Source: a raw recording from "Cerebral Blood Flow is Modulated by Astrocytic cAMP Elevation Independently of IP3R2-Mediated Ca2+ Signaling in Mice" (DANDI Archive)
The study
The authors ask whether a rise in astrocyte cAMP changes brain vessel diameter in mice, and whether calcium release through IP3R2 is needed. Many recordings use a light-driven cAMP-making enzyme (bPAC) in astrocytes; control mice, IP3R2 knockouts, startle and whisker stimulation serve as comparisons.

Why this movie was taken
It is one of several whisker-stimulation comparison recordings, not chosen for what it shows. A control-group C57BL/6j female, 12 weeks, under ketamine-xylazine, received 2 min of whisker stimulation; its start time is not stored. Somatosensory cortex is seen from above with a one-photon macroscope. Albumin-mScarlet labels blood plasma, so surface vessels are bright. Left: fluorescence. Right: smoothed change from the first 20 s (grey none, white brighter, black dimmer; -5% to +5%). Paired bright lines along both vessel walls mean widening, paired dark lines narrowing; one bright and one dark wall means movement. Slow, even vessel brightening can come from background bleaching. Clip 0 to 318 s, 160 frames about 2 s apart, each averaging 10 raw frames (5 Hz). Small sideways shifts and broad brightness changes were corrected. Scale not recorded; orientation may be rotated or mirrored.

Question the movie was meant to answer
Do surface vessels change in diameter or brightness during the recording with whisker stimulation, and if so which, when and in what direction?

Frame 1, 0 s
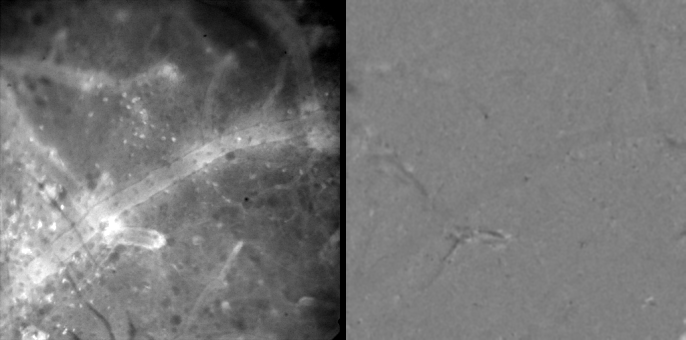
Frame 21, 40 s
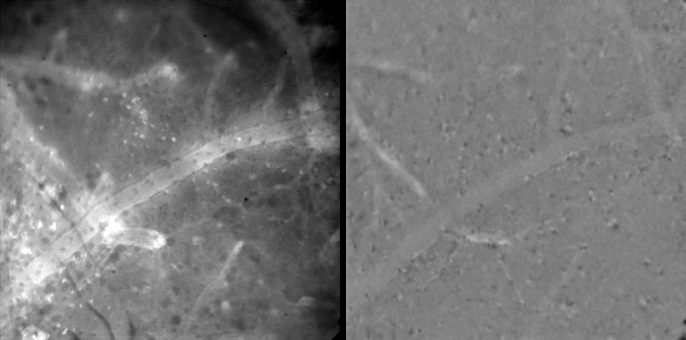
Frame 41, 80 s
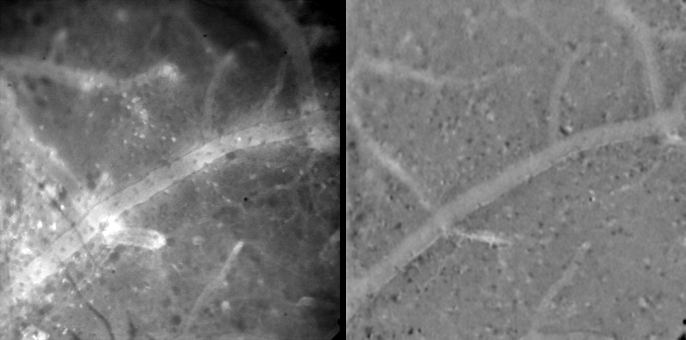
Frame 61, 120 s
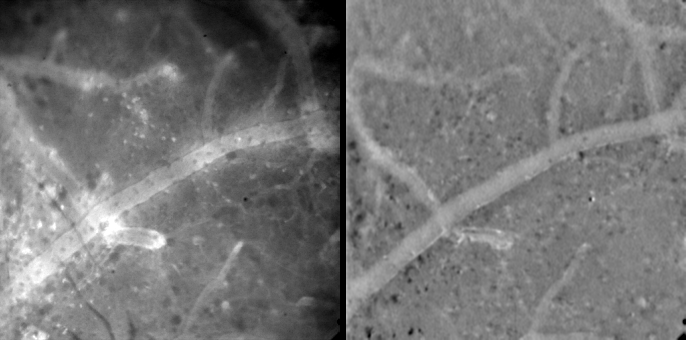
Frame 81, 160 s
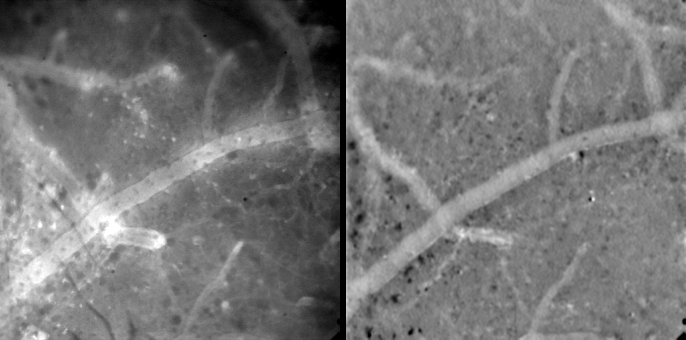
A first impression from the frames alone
The presumed arteriolar path swings repeatedly, starting inside the reference period, while the trunk only drifts. Seen: the fine vessel from the base is dark at 0 and 8 s, bright at 18 and 26 s, dark again at 36-40 s and bright at 62-72 s. The short vessel has dark stripes at 0-8 s, is bright at 26-40 s, weak at 44-54 s, bright at 62-80 s, weak near 108 s and bright at 118-126 s. The trunk shows only smooth brightening. Established: arterioles can show slow spontaneous vasomotion and flow variation. Inference: several excursions, tens of seconds apart, suggest ongoing slow vasomotion or flow change rather than single events. Because the reference is the first 20 s, it averages over one swing, so later lines are measured against a moving baseline. Small movement of a steep-edged vessel is the main alternative.

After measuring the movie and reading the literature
Flickering brain vessels look like slow-streaming veins
In one mouse brain movie, the flicker in a chain of surface vessels comes mainly from faint streaks creeping along inside the vessels, probably veins, rather than from arterioles rhythmically widening and narrowing; what the streaks are made of is not known.

The first reader saw a fine vessel, a short blunt vessel and an oblique branch swing between bright and dark while the trunk only brightened, and suggested slow arteriolar vasomotion or flow change. The swings are there, including inside the reference period: the fine vessel goes from -0.24% at 8 s to +0.52% at 18 s. They continue unchanged in size to the end, and residual image shift (at most 0.015 px SD) does not explain them.

Three tests limit the conclusion. Streaks could not be followed from the short vessel to the oblique branch under the trunk (r = 0.18, null 0.32); tributary signals did not predict lanes in the short vessel beyond chance for nearly all pairs; and neither scale, raw frames nor cell labels were available.

What is seen favours flow over vasomotion. The short vessel's walls vary independently (r = -0.11), its lumen contains separate lanes, and no trace has a rhythm above slow noise. Six of 12 vessels sampled show directed travel larger than any of 80 vessel-free lines, with the same direction in every third of the movie; the fine vessel is borderline and five vessels, including the trunk, show none. The lower tributary travels to the blunt end, the short vessel from there to its base, and the left side branch up to the oblique branch, which itself travels away from the trunk. Small vessels joining larger ones are venous, so I infer that these are veins and that the trunk, with its quiet lumen and weakly paired walls, may be an artery crossing them. The reader's "arteriolar path" is probably reversed; the alternative of flow change survives.

By the same rule the travel appears in 2 of 4 other movies: 2 of 5 vessels in another mouse, 1 of 7 in another field of this mouse, and 0 of 5 and 0 of 6 in the rest. It is not universal.

The moving material is unidentified. A fraction of a vessel width per second is probably far slower than blood; capillary medians are 0.48-1.42 mm/s. Rolling white cells, reported in mouse pial venules at baseline but not arterioles (the nearest paper), or wall-side red-cell streaks are guesses. Background division and shift correction act broadly and would not create opposed directions in neighbouring vessels, but averaging ten frames into 2 s could distort speed, and sampling effects are not fully excluded without raw 5 Hz frames.

The source paper could not be read. Practical lesson: flicker inside a lumen should not be scored as vasomotion without checking both walls and direction of travel. Raw frames with a scale bar and labelled white cells would decide the cause.

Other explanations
1. Arteriolar vasomotion (first reader), about 0.07. For: slow, irregular, ongoing. Against: independent lanes, unrelated walls, directed travel, no spectral peak.
2. Movement or focus change, about 0.04. For: neighbouring bright and dark stripes; one edge lane correlates 0.32 with focus. Against: shift SD at most 0.015 px, other correlations low, trunk still.
3. Unmixed tributary streams carried at a truly slow bulk flow, about 0.2. For: bright tributaries appear to continue into lanes in single frames. Against: nearly all tributary-lane correlations fail the shift null; speed very low for whole blood.
4. Fluid moving in or around the wall rather than in the lumen, about 0.1. For: slow, albumin-labelled. Against: signal fills the lumen; perivascular flow is classically along arteries (established knowledge).
5. Sampling artefact of fast flow in the averaged frames, about 0.1. For: raw frames not seen; speed differs between lags in the short vessel. Against: anatomically ordered directions, same sign in all thirds, none in the trunk.
6. Whisker response, about 0.02. Against: same size in every quarter; the stimulus time is not stored.

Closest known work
Nearest: PMC3610295 (opened, passages): leukocyte rolling at 8.1 per 100 um per min in pial venules at baseline, no interactions in arterioles. Same: cells moving slowly along venule walls. Differs: labelled single cells; here unidentified plasma-brightness streaks.
PMC9606131 (opened, passages): liver-secreted albumin labels including mScarlet, macroscope use, artery versus vein dilation to whiskers; no creeping streaks in the passages read.
PMC9191662 (opened, passages): velocity profiles in mouse cortical vessels; median capillary speeds 0.48-1.42 mm/s, much faster than any plausible scale gives here.
PMC5622169 (opened, passages): flow oscillations in rat pial arterioles and venules; no spatial streaks in passages read.
PMC10487464 (opened, passages): spontaneous vasomotion measured as diameter variation.
Abstracts only: PMC12096159 and PMC10942987 (vasomotion); PMC5355999 (red-cell aggregates at bifurcations).
Left as possibly new: a travelling plasma-brightness texture in some surface veins seen in ordinary 2 s averages.

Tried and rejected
Against my reading: no streak link across the trunk (0.18 versus null 0.32), fine vessel borderline, low blunt vessel, upper branch and both right tributaries without travel, two movies negative; tributary-lane matches fail; short-vessel speed not constant between lags, and oblique edge lane peaks at only -2 px at 2 s; lower-tributary lag peak only -2 then -1 px, although its asymmetry is clear.
Nulls: full time shuffling destroys slow persistence and exaggerates significance. I replaced it by reversing 8-frame blocks at random, which cannot give z above about 4.5; the six clear vessels reach 3.5-4.2.
Not used: speed fits for the lower tributary (nan) and top-right vessel (search limit); lag-map arrows across paired walls and on the lower-left trunk, probably edge effects, so its pixel count is not evidence; oblique-branch width (one wall buried).
Width: short-vessel width SD 0.48-0.77%, trunk 0.54-0.77%, so small real width changes of this size are not excluded; both shrink apparently by 0.4-0.8 px over the movie, as background change alone could cause; short-vessel lumen brightness and apparent width correlate at -0.46.

